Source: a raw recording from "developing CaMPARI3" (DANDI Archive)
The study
CaMPARI is a fluorescent calcium sensor that violet light converts permanently from green to red while calcium is high; its fluorescence also dims reversibly on binding calcium. The authors expressed CaMPARI1 and candidate variants in mice with viral vectors and compared them by two-photon imaging of living visual cortex.

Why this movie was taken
It is one of many recordings for comparing variants, not chosen for what it shows. Variant 11 was delivered by retro-orbital PHP.N-capsid virus; P60 mouse, visual cortex, 100 µm deep by the recording's name, 950 nm, during visual stimulation (type and timing not stored). Left: fluorescence; active neurons should get darker. Right: same area, fall below each pixel's 85th percentile in noise units, so dimming is white. Clip 0 to 59.6 s, 150 frames, 0.4 s apart, each averaging 12 raw frames (5335-7134 of 9640); smoothed; 172x172 px crop, enlarged 2-fold. Crop and excerpt were placed using the authors' traces, so not a random sample. No motion or bleaching correction; noise, tissue movement, bleaching, stray light or vessel shadows can also show on the right. Scale not recorded; orientation may be rotated or mirrored.

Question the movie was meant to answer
Does fluorescence change locally during the clip, where and when, and could it reflect calcium rather than movement or noise?

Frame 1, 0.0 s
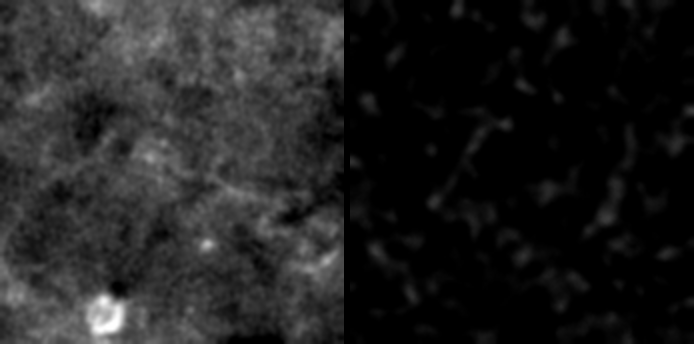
This is superficial visual cortex in a living mouse, probably near the layer 1 to layer 2/3 border at 100 µm, where a dense felt of dendrites and axons surrounds sparse cell bodies. Virus from the bloodstream has delivered a CaMPARI variant to these cells, and its diffuse, mottled signal comes mostly from this neuropil. One cell body stands out as a bright ring around a darker centre, probably sensor in the cytoplasm but largely absent from the nucleus. Thin strands crossing the neuropil are probably dendrites or axons, while the dark patches could be vessels or weakly expressing cell bodies.

When a neuron fires, calcium enters through voltage-gated channels; synaptic input can also raise it locally in dendrites. Calcium-bound CaMPARI dims, then recovers as pumps and exchangers clear the ion, so visually driven activity should appear as transient darkening confined to a cell or process.

The tissue now looks close to rest: the dimming map holds only weak, scattered patches, and the ringed cell does not stand out in it. Two faint, elongated streaks could be processes with slightly raised calcium, but a single frame cannot separate that from noise or slight tissue movement.

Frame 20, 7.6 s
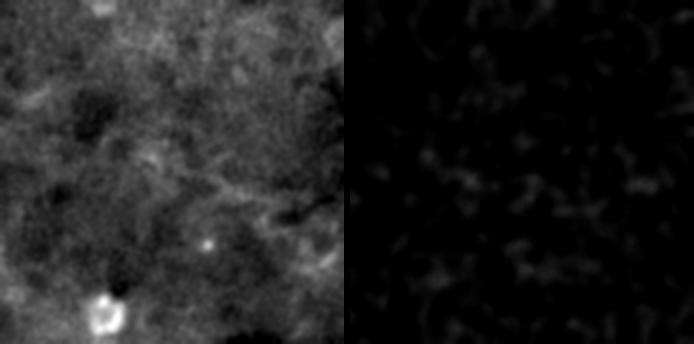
The ringed cell probably had a brief rise in calcium and then recovered. A soma-sized dimming starts at about 2.0 s, peaks at 2.8 to 3.2 s, when the soma is about 5% below its bright level, and is gone by 4.4 s. That would fit a short burst of spikes opening voltage-gated calcium channels, with pumps and exchangers then clearing the ion so that CaMPARI brightens again.

The evidence is moderate. The neuropil also dims at 2.4 to 3.2 s, but only by about 2%, so a change shared by the whole field may contribute without accounting for the soma. At 3.6 to 4.0 s most of the neuropil has recovered while the cell stays dimmed, which favours a cellular response. The soma keeps its outline and the tissue hardly moves sideways, so lateral movement is an unlikely cause.

The two streaks from the opening frame do not persist, so they remain weak evidence for active processes. Cell and neuropil reach their brightest near 5.6 s. By 7.6 s only scattered patches remain, and the ringed cell is again near its resting brightness.

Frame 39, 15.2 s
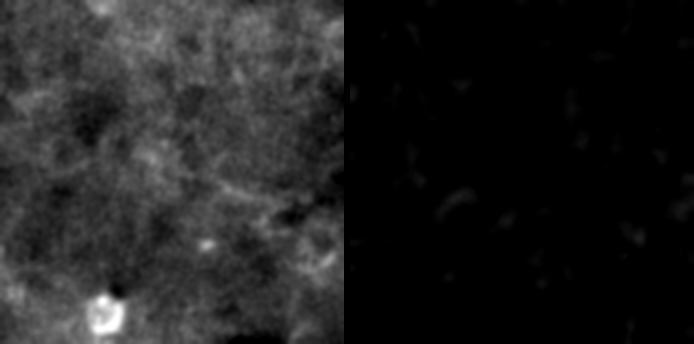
The ringed cell probably had a second calcium rise, larger than the first. Soma-sized dimming builds from 9.6 s, peaks at 10.4 s, about 7% below the cell's bright level, is still strong at 10.8 s and fades through 11.2 to 11.6 s. Another short burst of spikes, followed by calcium clearance, would explain this. Two peaks about 7 s apart could reflect repeated visual drive, but stimulus times are unknown.

The surrounding neuropil dims by only about 2% at 10.4 s and largely recovers by 10.8 to 11.2 s while the cell stays dimmed. The neuropil also dims broadly at 8.0 to 8.4 s and at 12.8 s, when the cell falls little more than its surroundings, so field-wide changes alone do not readily explain the peak at 10.4 s. Those broader changes could be shared activity across many fine processes, or changes in how much light reaches or leaves the tissue.

By 15.2 s cell and neuropil are back near their brightest. A faint curved streak of dimming then is too weak to count as an active process.

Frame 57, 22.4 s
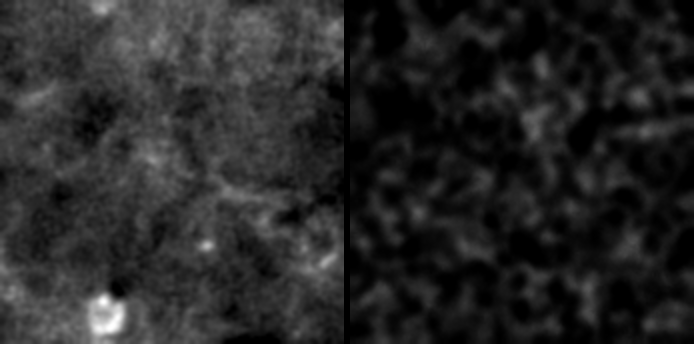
The tissue stays mostly near rest, then the neuropil dims almost everywhere within about a second, between 21.2 and 22.4 s. Synchronous calcium entry into many axons and dendrites, as during shared visual drive, could do this. So could a change in light common to the field: every part falls by a similar small fraction, about 2% overall, and fine structure keeps its contrast apart from that loss. In mouse visual cortex, blood absorbing light makes even calcium-insensitive GFP appear dimmer during visual stimulation (PMC12119086). A focus shift is less well supported, because structures do not blur. The straight streak within the dimming could be one active process, but it appears only in this last frame.

The ringed cell does not stand out in this dimming, so there is no sign that it fired strongly. At 16.4 s a faint, roughly ring-shaped dimming lies close to it, but other patches are as strong and it is gone by 17.6 s. The soma dims weakly at 20.4 to 20.8 s, only about 2% more than its surroundings. No convincing third response follows, which weakens the earlier suggestion of repeated visual drive every 7 s or so.

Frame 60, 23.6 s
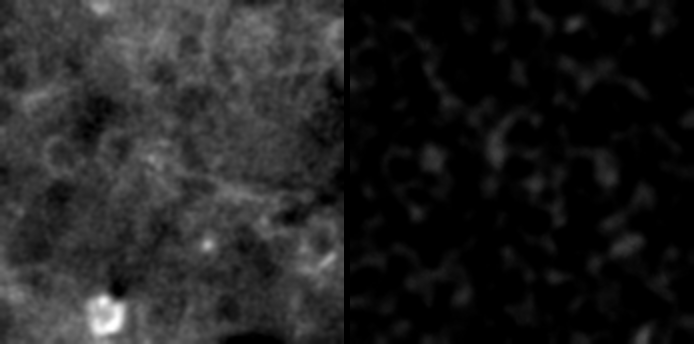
The neuropil returns toward its brighter state: diffuse dimming is strongest at 22.8 s, weakens at 23.2 s and is mostly gone by 23.6 s. Recovery within about a second could reflect calcium being pumped out of many fine processes, or the end of a change in light shared by the whole field. As the dimming fades, two faint rings with dark centres can be made out side by side in the neuropil, probably weakly expressing cell bodies with sensor-poor nuclei. Their contrast is close to the noise, so their appearance does not by itself show that the focal plane moved.

The straight streak from 22.4 s blurs and is gone by 23.6 s, so it gives little support for an active process. A curved band of dimming near the centre appears by 23.2 s and persists at 23.6 s; it could be a process with raised calcium, or noise on a fine structure. The bright ringed cell dims and recovers with its surroundings, within about 1%, so again there is no sign that it fired strongly.

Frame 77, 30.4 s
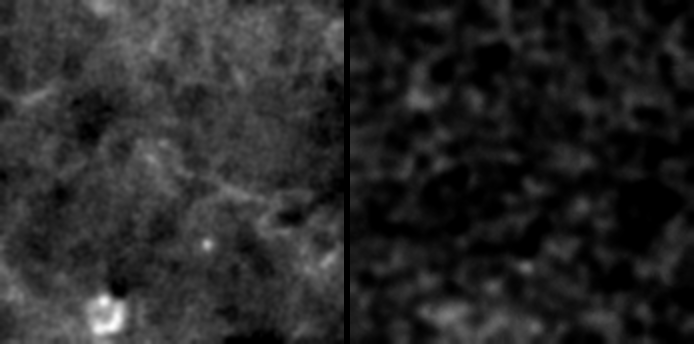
The neuropil dims twice in this stretch, at 25.2 to 25.6 s and again from 30.0 s, with a quieter spell between. During the first, a small bright element in the neuropil across the field from the ringed cell dims far more than anything else, about 12% at 25.6 s against about 2.5% for the neuropil, and recovers by 26.4 s. Local calcium entry into a varicosity or a short length of process would fit a compact dip lasting about a second. A small structure passing briefly out of focus could also do it, although the rest of the field shows no general loss of sharpness.

The neuropil is bright again at 29.2 s, as expected when calcium is low. By 30.4 s dimming spreads across the whole field and is strongest in the tissue around the ringed cell. One patch overlaps that cell but extends beyond it into neuropil, so a third burst of spikes is possible but not convincing. Shared calcium entry into many axons and dendrites could cause the broad change; so could a change in light common to the field, since all parts fall by a similar fraction and fine structure keeps its contrast. The central curved band from 23.6 s is gone by 24.8 s, leaving little support for an active process.

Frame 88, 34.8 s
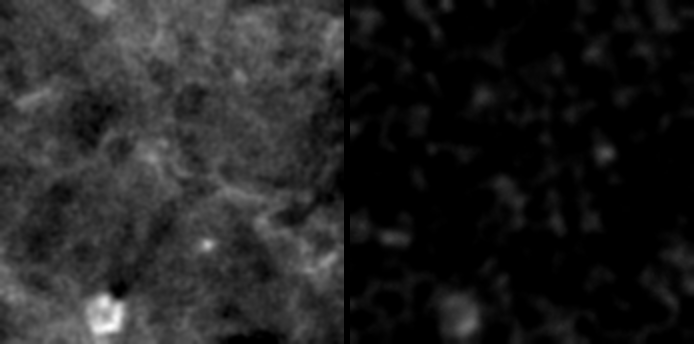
The ringed cell probably has its clearest calcium rise so far. Already dimmed at 30.4 s and only partly recovered at 31.2 s, it dims again from 31.6 s over its whole soma, reaches about 8% below its bright level at 32.4 s, stays near 7% through 34.0 s and is fading but still visible at 34.8 s, longer than either earlier episode. Several bursts of spikes, or sustained firing, could keep calcium entering as fast as pumps and exchangers remove it, holding CaMPARI in its dimmer state. Slow release by the sensor could also stretch the dimming, since CaMPARI1 unbinds calcium several times more slowly than CaMPARI2 (PMC6202339); the speed of this variant is not known here.

The neuropil follows a different course, which supports a response of the cell's own. It stays about 2% down from 31.2 s while the soma falls to 8%, and by 34.8 s it has nearly recovered while the soma remains 5% down. The earlier patch at 30.4 s was mostly part of the field-wide change.

The ring keeps its size, position and dark centre as it dims, which makes movement less likely, though a small axial shift is not excluded.

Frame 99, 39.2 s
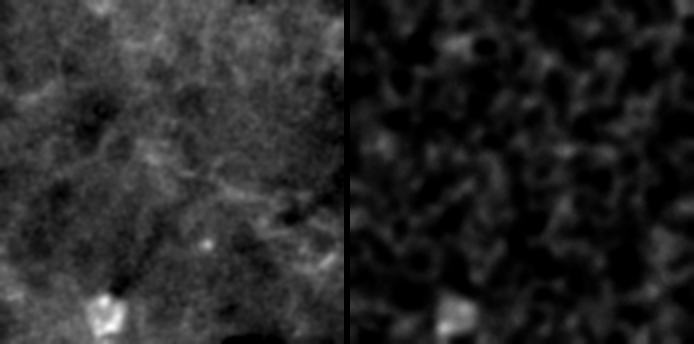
The ringed cell recovers partly, then probably undergoes a new calcium rise, its strongest so far. At 35.6 s the neuropil is near its brightest and the soma patch has almost faded, but the cell is still about 3% down, so calcium or calcium-bound sensor may not have fully cleared. Dimming strengthens from 36.4 s, peaks at 37.6 s at about 9%, and remains near 7% at 39.2 s. Renewed spiking that opens voltage-gated calcium channels would explain this, with entry outpacing clearance for a couple of seconds. At 38.4 s the neuropil quiets to about 1% while the soma stays 6% down, the patch having a weaker centre, as expected if the sensor is mainly cytoplasmic.

A second patch appears at 37.2 to 38.0 s beside the bright, looped process across the field and weakens by 38.4 s; it could be another active cell or process, but is brief.

The soma's outline and dark centre stay in place while it dims, which argues against movement as the main cause. The broad neuropil dimming at 39.2 s is shallow and common to the field, so it may reflect shared activity or a change in light.

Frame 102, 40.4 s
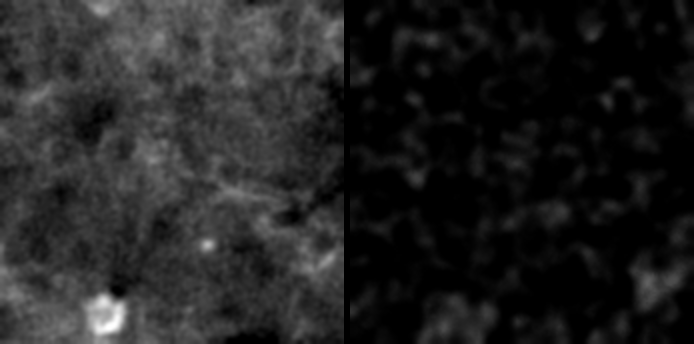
The ringed cell's calcium rise is subsiding. After a partial recovery at 38.8 s its soma is strongly dimmed again at 39.6 s, about 8% down, then 6% at 40.0 s and 4% at 40.4 s, so it is well on the way back but not yet at rest. From the onset at 36.4 s the episode has lasted about 4 s, with two peaks, which fits repeated spiking followed by pumps and exchangers clearing calcium once firing slowed.

The second peak is less cell-specific than the first: the neuropil dims to about 3% at 39.6 s and quiets over the same second, and the residual patch at 40.4 s spreads beyond the soma. The shared change accounts for nearly half of the cell's brightening here; the rest is the cell's own.

The patch beside the looped process, which had weakened by 38.4 s, is present again at 39.6 s and persists at 40.4 s, when most neuropil is quiet. That modestly strengthens the case for local calcium in a process or small cell there, although bright, sharp-edged structures also respond readily to small shifts. A thin oblique streak at 39.2 to 39.6 s is gone by 40.0 s, so remains weak evidence.

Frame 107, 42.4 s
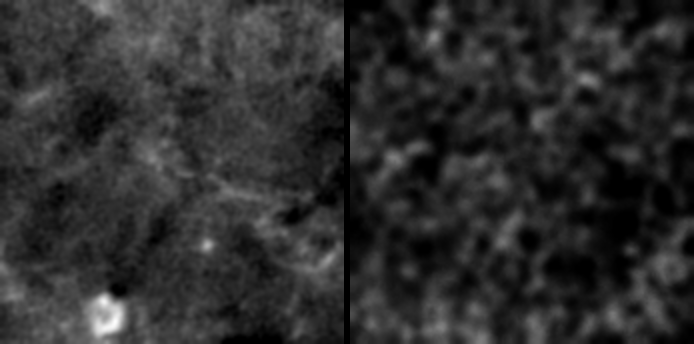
The ringed cell completes its recovery: it is within about 1% of its bright level by 41.2 s, as expected once spiking stops and calcium is cleared. The neuropil is near its brightest at the same moment, then dims across the whole field by 42.4 s, by about 4%, the deepest field-wide change so far. Calcium entering many axons and dendrites together could do this. A change in light common to the field, for example more blood absorbing it, would also fit, because bright and dark regions fall by nearly the same fraction, fine structure loses almost no contrast beyond that, and nothing shifts sideways. Focal drift is therefore not favoured.

The ringed cell shows no new response of its own: at 42.4 s it is down by about 6%, little more than the tissue around it. The patch beside the looped process also weakens by 41.2 s, consistent with calcium clearance there, and returns with the general change.

Two narrow bands of dimming begin before the field-wide change, one at 41.2 s and a broken one near a faint ring at 41.6 s, and persist to 42.4 s. They could be active processes, but are barely stronger than patches expected from noise.

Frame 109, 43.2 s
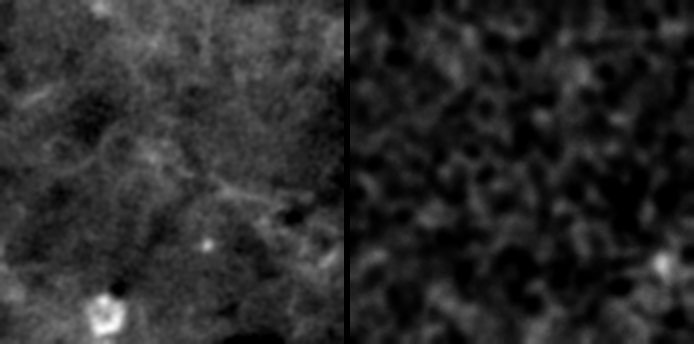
The neuropil begins to recover but is far from rest: its broad dimming is deepest at 42.8 s, about 4%, and is still about 3% at 43.2 s. Slow calcium clearance from many fine processes could do this, as could the gradual end of a change in light shared by the field. Refocusing is not favoured, since a curved process beside the faint rings is visible throughout and fine structure shows no general sharpening. The broken band near those rings weakens by 42.8 s and the other narrow band is gone by 43.2 s, so neither gives lasting evidence for an active process.

The looped process does the opposite. Dimming gathers on its lower limb at 42.8 s and becomes compact and the strongest in the field at 43.2 s, where that limb is about 10% down against 3% for the neuropil. Recurrence here while the neuropil recovers could mean renewed local calcium entry. The limb itself fades, which is what dimming sensor would look like, but a slight axial shift of this bright, thin structure would look much the same.

The ringed cell is still about 5% down, only slightly more than its surroundings, with no soma-shaped patch and no clear new response.

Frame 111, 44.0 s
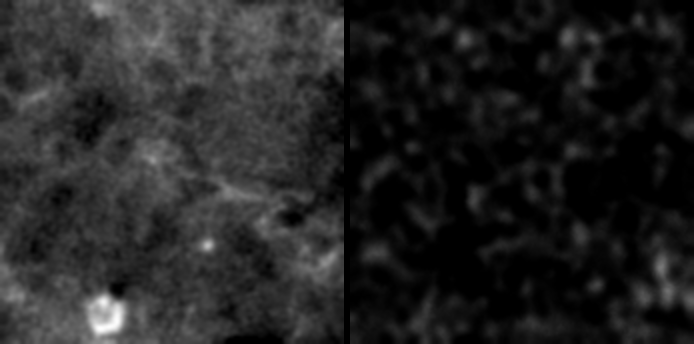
The neuropil continues to brighten, but only part of the way: it is still about 2% below its bright level at 44.0 s, with the remaining dimming thin and scattered. Falling calcium in axons and dendrites or a lifting of the shared change in light would both fit, and neither is distinguished here. The paired faint rings and the curved process beside them lose some contrast by 44.0 s while the neuropil goes on brightening, so their visibility and the neuropil's brightness are not linked.

The patch at the looped process stays compact at 43.6 s, with the lower limb still almost 10% down, then weakens and breaks into several small spots by 44.0 s. Fading calcium in a process could do this, but spots strung along a bright, sharp-edged structure also fit slight movement.

The ringed cell brightens along with the tissue around it and is about 3% down at 44.0 s, within about 1% of its surroundings, which supports the view that no new response began. A thin streak just outside its edge at 44.0 s is too faint and brief to interpret.

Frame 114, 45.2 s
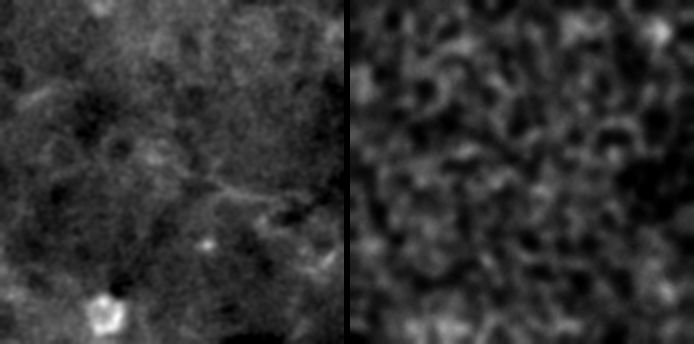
The neuropil pauses about 2% below its bright level at 44.0 to 44.4 s, then dims across the field, slightly at 44.8 s and to about 4.5% by 45.2 s. Calcium entering many axons and dendrites together could do this. A change in light shared by the field remains just as possible, since fine structure keeps its contrast. One of the paired faint rings, probably a weakly expressing cell body, sharpens around its dark centre as the dimming spreads, whereas a ring faded during similar dimming at 42.4 s. Ring visibility therefore gives no support to drift as the cause, without establishing shared activity.

The strongest dimming is a compact spot near the edge of the field far from the ringed cell, about 11% down at 45.2 s. It could be calcium in a small process, but is only slightly stronger than the largest patches expected by chance.

The ringed cell shows no clear response of its own. By 45.2 s dimming covers its soma but also the adjacent neuropil, so a new calcium rise is possible only if it outlasts the field-wide change. The patch at the looped process weakens by 44.4 s and returns with the general dimming, so it shows no independent calcium entry here.

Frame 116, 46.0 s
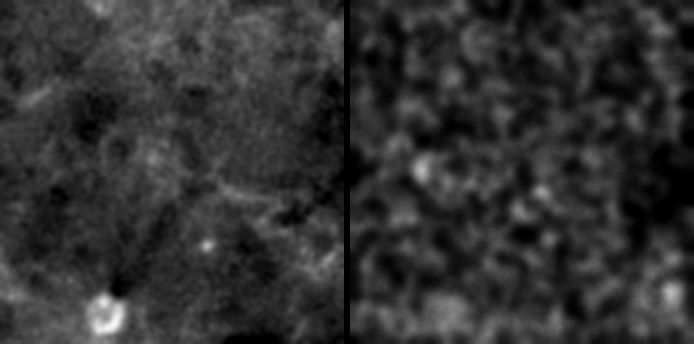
The whole tissue passes through its deepest dimming so far, and the ringed cell goes with it. The neuropil falls to about 5% at 45.6 s and eases only slightly by 46.0 s; the soma reaches about 8% in the same frame and eases in parallel. It exceeds its immediate surroundings by less than 2%, far less than the 6% near 37.6 s, so there is little evidence for a calcium rise of its own. The soma-sized patch at 46.0 s blends into nearby neuropil that is dimmed almost as much. Shared calcium entry or a change in light across the field could both produce this.

A dark band leading away from the ringed cell, possibly a small vessel or its shadow, becomes clearer. If it is a vessel, more blood there would fit light being absorbed, but this is a guess.

A compact dimming strengthens beside one of the faint rings from 45.6 to 46.0 s, reaching about 11% as the neuropil begins to recover. It could be local calcium in a cell edge or process, though it is barely beyond noise. The patch at the looped process remains strong while the field-wide dimming eases, modestly reviving local calcium entry there, though that bright structure remains sensitive to movement.

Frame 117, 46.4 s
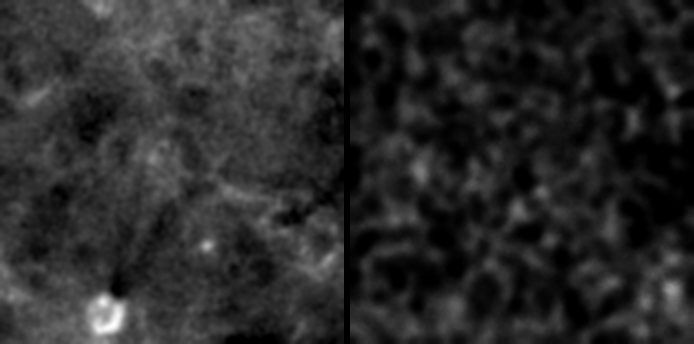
The ringed cell and the neuropil brighten together, with no sign of a separate calcium event in the cell. The soma-sized patch of dimming seen at 46.0 s is now smaller and fainter; the soma is about 5% down and the tissue around it about 3%, both recovering at a similar pace. This remains much weaker evidence for a response of its own than the episode around 37.6 s.

The neuropil's recovery could reflect calcium leaving many axons and dendrites, or a shared change in light wearing off. The movement seen here gives no way to choose: one faint ring, probably a weakly expressing cell, loses some contrast, but by no more than it fluctuates anyway.

The compact dimming beside that pair weakens but persists. The patch at the looped process fades less and is now among the strongest in the field, so it outlasts the general dimming further. That is compatible with lingering local calcium, though a small displacement of this bright process could also sustain it.

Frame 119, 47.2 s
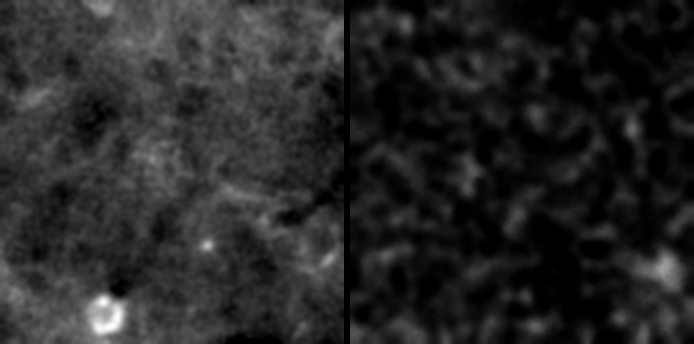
The looped process, or a small cell beside it, keeps dimming while the rest of the tissue recovers. Between 46.8 and 47.2 s its scattered spots merge into one compact patch, the strongest in the field, with a fainter arm reaching across the lower part of the loop. Its lower limb is about 8% down at 47.2 s, while the neuropil has eased to less than 3%. Renewed calcium entry into a local process could do this, and the contrast with the quieting neuropil argues against a uniform loss of light as the whole cause.

A small axial movement remains possible. The loop's lower edge fades and a short bright segment stays distinct, much as at 43.2 s, but fading of that edge is simply the dimming itself and does not show which cause is at work.

The ringed cell is still about 4% down, close to the 3% of its surroundings, and shows only faint traces of dimming, so no response of its own developed. The compact dimming beside the paired rings has faded by 46.8 s, leaving little support for lasting calcium there.

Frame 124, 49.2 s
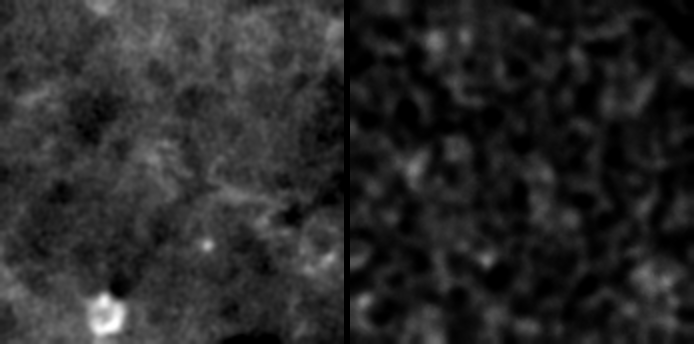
The neuropil eases to about 2% below its bright level at 48.0 to 48.4 s, with little visible dimming, then slips back to about 3% by 49.2 s. It does not reach its full earlier brightness, so calcium in axons and dendrites may be only partly down, or light from the field may be slowly declining. The weak, scattered dimming at 49.2 s follows no clear cell or process. A patch left of centre strengthens slightly at 47.6 s but is gone by 48.4 s, too brief to count as a response.

At the looped process, the strong dimming spreads along the lower edge at 47.6 s, breaks up by 48.0 s and stays weaker afterward. Calcium clearance could do this, and so could a small return toward focus. The loop encloses a darker centre and is similar in size to the ringed cell, which suggests it may be a weakly expressing cell body rather than a process.

The ringed cell brightens to within about 1% of its reference at 48.4 s and dips again with the neuropil, with no soma-shaped dimming, so no new firing is evident.

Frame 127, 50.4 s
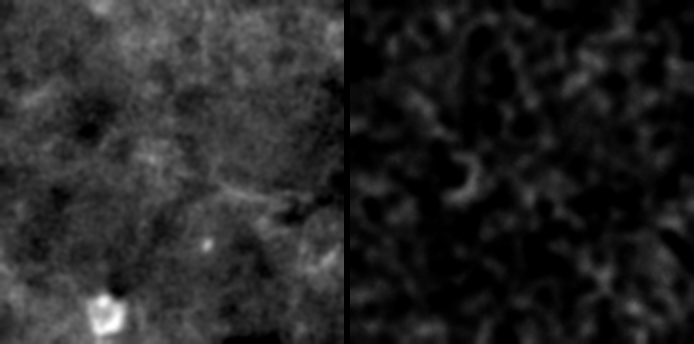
The neuropil stays mildly dimmed, about 3% below its bright level through 50.0 s, and eases only slightly by 50.4 s. Its weak, scattered patches thin without following any cell, so most were probably noise on top of a shared change.

One exception develops against this background. A crescent of dimming near the centre emerges faintly at 50.0 s and becomes continuous by 50.4 s, about 5% beyond the neuropil. Calcium entering a curved process, or the cytoplasmic rim of a weakly expressing cell, could produce this shape. A curved structure leaving focus is also possible, and a single faint event cannot separate the two.

The looped structure, probably a cell body, dims slightly less after 49.6 s, in step with the neuropil, so no renewed local calcium entry is evident. The ringed cell also follows the neuropil, about 2 to 3% down, with no soma-shaped dimming to suggest firing.

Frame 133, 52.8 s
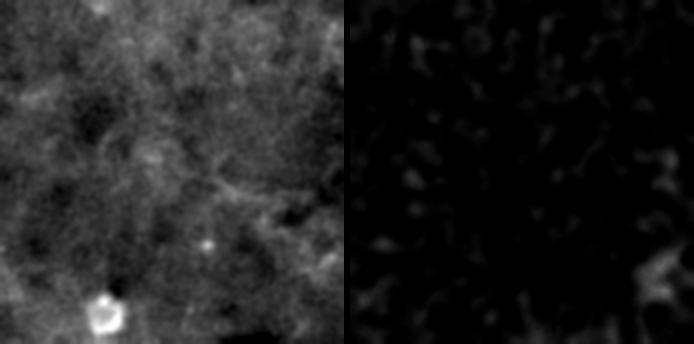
The looped structure, probably a weakly expressing cell body, undergoes another local dimming while the neuropil recovers. Dimming gathers there by 51.6 s amid a mild general rise, is compact and strongest in the field at 52.0 s, and persists through 52.8 s, when the structure is still about 4% down and most of the neuropil has come back to within 1% of its bright level. Calcium entering this cell and outlasting the general change would explain that, and uniform light loss would not.

A small axial movement remains possible. The loop is a fairly clear ring at 51.2 to 51.6 s, then its lower edge fades, as at 43.2 and 47.2 s; that fading is the dimming itself, and the rest of the field shows no general loss of sharpness.

The central crescent is strongest at 50.4 to 50.8 s, shrinks by 51.2 s and is gone by 51.6 s, so it remains weak evidence for activity. A separate compact spot in the neuropil below the loop is strong at 50.8 to 51.6 s and then fades, equally brief. The ringed cell follows the neuropil and shows no sign of firing.

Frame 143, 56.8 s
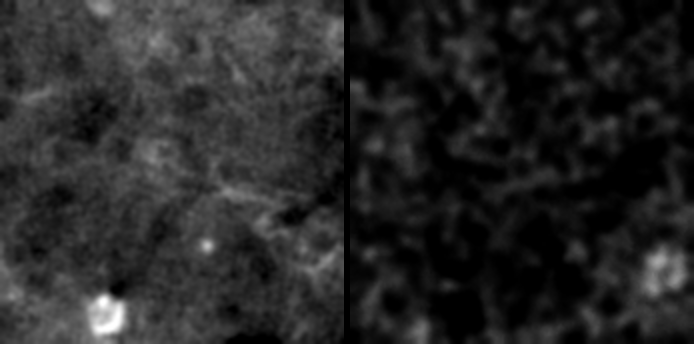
The looped structure, probably a weakly expressing cell body, never settles fully. It stays 4 to 5% below its bright level from 53.6 s even when the neuropil is only 1 to 2% down, then strengthens to about 6.5% and a compact ring of dimming by 56.8 s, the strongest in the field. Calcium rising in cytoplasm around a sensor-poor nucleus could produce that ring. However, it is centred on the loop's lower edge rather than on the loop itself, and a deficit this long-lasting also fits slow axial drift, or bleaching of this structure, better than brief firing.

The neuropil dims mildly at 54.0 s, quiets from 54.8 to 56.0 s, then dims broadly by 56.8 s. Shared calcium entry into fine processes or a change in light common to the field could do this; one dimmed band follows the long process's extension.

The ringed cell rises to about 1% above its reference at 56.0 s, then falls back by about as much as the neuropil at 56.8 s. It looks undimmed only because it started brighter, so it neither shows firing nor rules out a shared loss of light.

